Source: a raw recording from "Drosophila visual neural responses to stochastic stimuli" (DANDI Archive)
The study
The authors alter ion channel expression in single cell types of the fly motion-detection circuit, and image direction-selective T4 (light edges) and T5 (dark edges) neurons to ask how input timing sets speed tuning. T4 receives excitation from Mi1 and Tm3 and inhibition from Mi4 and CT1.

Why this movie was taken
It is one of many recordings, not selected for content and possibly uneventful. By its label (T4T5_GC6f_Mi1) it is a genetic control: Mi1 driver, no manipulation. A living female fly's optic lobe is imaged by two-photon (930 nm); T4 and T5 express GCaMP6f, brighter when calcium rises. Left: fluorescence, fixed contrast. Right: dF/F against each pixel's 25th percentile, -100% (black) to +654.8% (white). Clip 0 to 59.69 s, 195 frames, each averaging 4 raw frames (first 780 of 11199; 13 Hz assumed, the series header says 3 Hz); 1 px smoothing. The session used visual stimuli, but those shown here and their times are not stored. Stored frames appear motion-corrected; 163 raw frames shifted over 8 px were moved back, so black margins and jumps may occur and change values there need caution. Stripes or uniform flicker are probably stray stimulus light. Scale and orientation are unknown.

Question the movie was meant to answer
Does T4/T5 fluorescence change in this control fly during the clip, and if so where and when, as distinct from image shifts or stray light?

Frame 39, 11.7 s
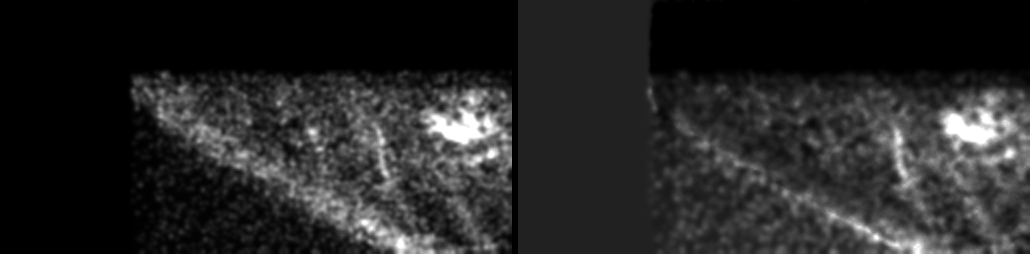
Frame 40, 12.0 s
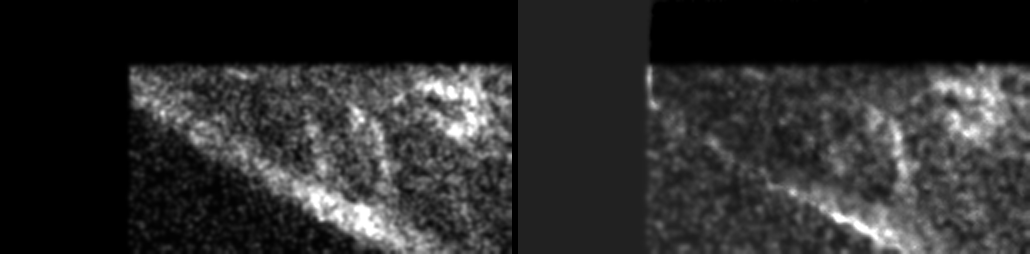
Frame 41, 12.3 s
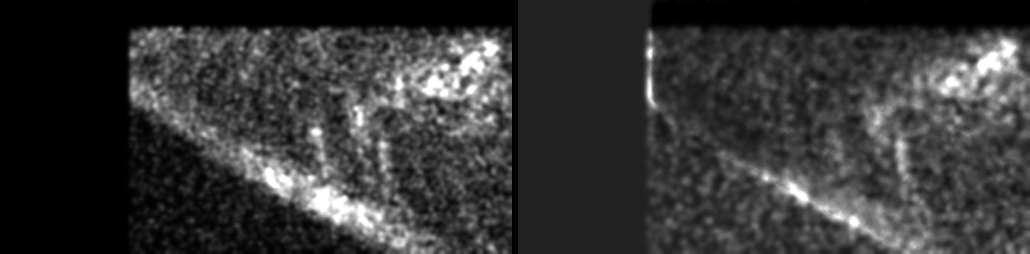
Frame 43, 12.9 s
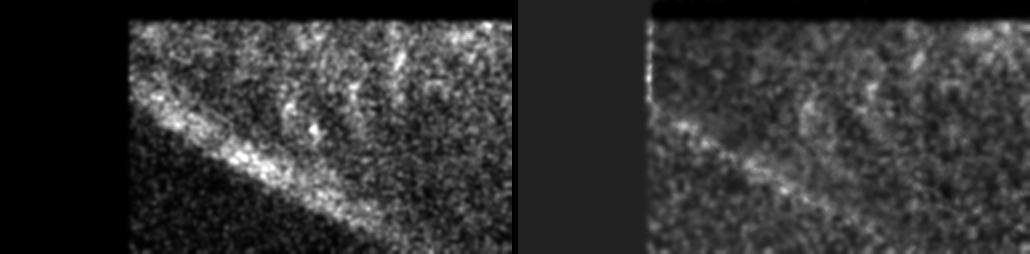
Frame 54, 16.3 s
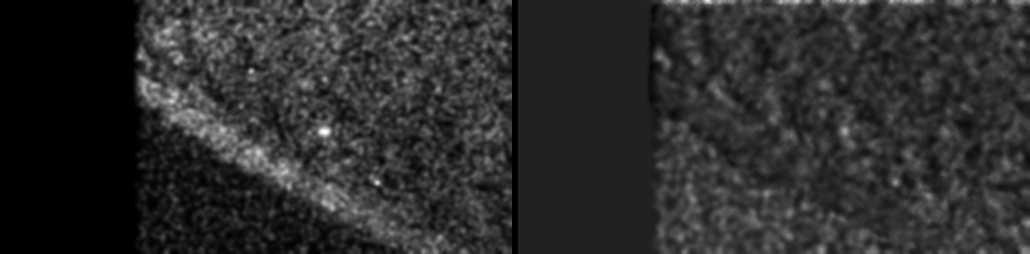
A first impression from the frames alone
The activity sequence is mirrored in time to within one averaged frame, for light and for dark changes. The matched patterns in the notes obey one rule. Light pairs 11.4/35.4, 11.7/35.1, 12.0/34.8, 12.3/34.5 and 12.6/34.2 s each sum to about 46.8 s. Dark pairs 23.7/47.4, 24.0/47.1 and 24.3/46.8 s each sum to about 71.1 s. The third light sweep repeats the first 48.0 s later (11.4 to 59.4, 11.7 to 59.7 s). The deep cluster leads the band's far end in the forward sweep and follows it in the reverse one, so the order reflects which columns are reached, not conduction from dendrite to terminal. Inference: an edge of constant speed crosses the same retinotopic cells both ways. The stimulus could be reconstructed from the tissue although its record is missing, and pairs that break the rule would reveal direction-dependent latency.

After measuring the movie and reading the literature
Reversed sweeps replay the activity map backwards
In four of six flies, sweeps of activity in the motion-vision area come back in reverse order to within about a third of a second at most active points, as expected if unseen edges crossed a map of visual space one way and then the other.

T4 and T5 neurons form a map of visual space, so an edge crossing the screen should draw a moving stripe of calcium and the reverse edge should draw it backwards. The decisive tests, raw 13 Hz frames and the stimulus log, are not available, so the stimulus is inferred.

What fails comes first. The dense band joins only the light sweeps. The dark mirror bends after frame 82. The early bump at frames 30-35 has no unique mirror. Of five other flies, one of the same genotype is marginal for light and negative for dark, and the toxin fly shows no ordered sweep.

What holds: in the main movie, light sweep one against two gives an anti-diagonal with slope -0.94 and sums of 153-155 frames. At 304 active pixels forward and reverse peak times are opposed (rho -0.92), and 90% lie within one averaged frame of the median sum, against 36% by chance; for dark, 103 pixels give 92% against 32%. Sweep-free windows give contrast of at most 0.15 in 10 of 10 pairs, against 0.55-0.57. The rule is clear for both polarities in four of six flies, all controls. Median sums agree within about a frame in three; the fourth is about four frames lower for an unproven reason.

Could processing produce it? Four-frame averaging limits precision to about 0.3 s and hides finer departures, but does not reverse an order. Motion correction is unlikely, since two of the four flies have no moved-back frames on record. The excerpt gives one reversal per polarity and cuts the third sweep.

The deep cluster leads the band's far end by 1.1 frames forward and lags by 1.9 in reverse, so in this fly their order follows position in visual space, not conduction.

Light outside the tissue gives a partial independent record. In the main movie and one other it rises around the light sweeps, stays high, and falls around the dark ones, as when an edge fills the screen. Four movies gave no usable timing.

The reading is a 48 s block: light edge, dark edge, then both reversed. Reversal and timing are seen; edge shape, direction on screen and constant speed are untested. "Same columns" is supported, "same cells" is not.

The source paper could not be opened. The nearest opened paper, PMC8769539, already maps T4/T5 responses to ON and OFF edges in several directions. What is left is a timing check for recordings without a stimulus log, not new biology.

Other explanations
1. Image shift or motion correction. For: black margins coincide with responses in the main movie. Against: ridges in 2829 and 2245, whose records list no moved-back frames, and lost pixels were masked. All stored frames were still motion-corrected. About 2%.
2. Stray light sweeping the image. For: stray light does change with the sweeps. Against: it is a slow rise and fall, while the sweeps follow band and fibre shapes, and the band answers light only. About 1%.
3. Conduction along cells or a self-generated wave. Against: cluster and band swap order (main movie only), and sums agree in three flies. Under 1%.
4. Stepped edges or bars in reversed order. Thin bars or flashes are disfavoured by the held corner light in two movies; stepped filling of the screen is not excluded at 0.3 s. About 6%.
5. The same direction-selective cells answering both ways. Not resolved: median amplitude index near zero, but pixels pool subtypes.

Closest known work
Nearest: PMC8769539 (Sci Adv 2022; opened, passages). Same: GCaMP6f in T4/T5, ON and OFF edges moved in several directions, retinotopic terminals, receptive field centres mapped. Differs: single axon terminals sorted by direction and polarity; no time-mirror plot or sum rule in the passages read. Left as new: only the mirror-sum display and its use to recover epoch timing when the stimulus log is missing, a method point, not biology.
- PMC13211874 (eLife 2026; opened, passages). ON/OFF edges in four directions used to extract T4/T5 regions; C2/C3 block; no mirrored sequence in the passages read.
- PMC10522332 (eLife 2023; opened, passages). 930 nm, 6-13 Hz, T4/T5 regions sorted by light v dark edges; a study of turning behaviour.
- PMC5047565 (PLoS One 2016; opened, passages). Topographic lobula plate maps of T4/T5 terminals; gratings, no timing.
- PMC5582866 (eLife 2017; not opened). T4/T5 directional tuning, search abstract only.

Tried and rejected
- Registration to the quiet template: unreliable in frames with lost margins (hits the search limit); small shift search and masks used instead.
- Whole-field correlation matrices: ridges mixed with luminance blocks; replaced by local baselines.
- Fine-scale same-cell test: weak, limited by noise. In the main movie reversed pairs (0.09-0.29) are no less alike than same-direction repeats L1-L3 (0.12-0.27), so it cannot separate cells.
- L1 v D2 line: slope 0.02 (-1.02 to 1.21), spoiled by one outlying frame; not used.
- Dark band timing: no ordered response.
- Corner light as a start-time check: failed outside the main movie and rec_15982724.
- Uniqueness of the early bump's mirror: ambiguous.
- Raw 13 Hz data, stimulus log, later repeats: not available.

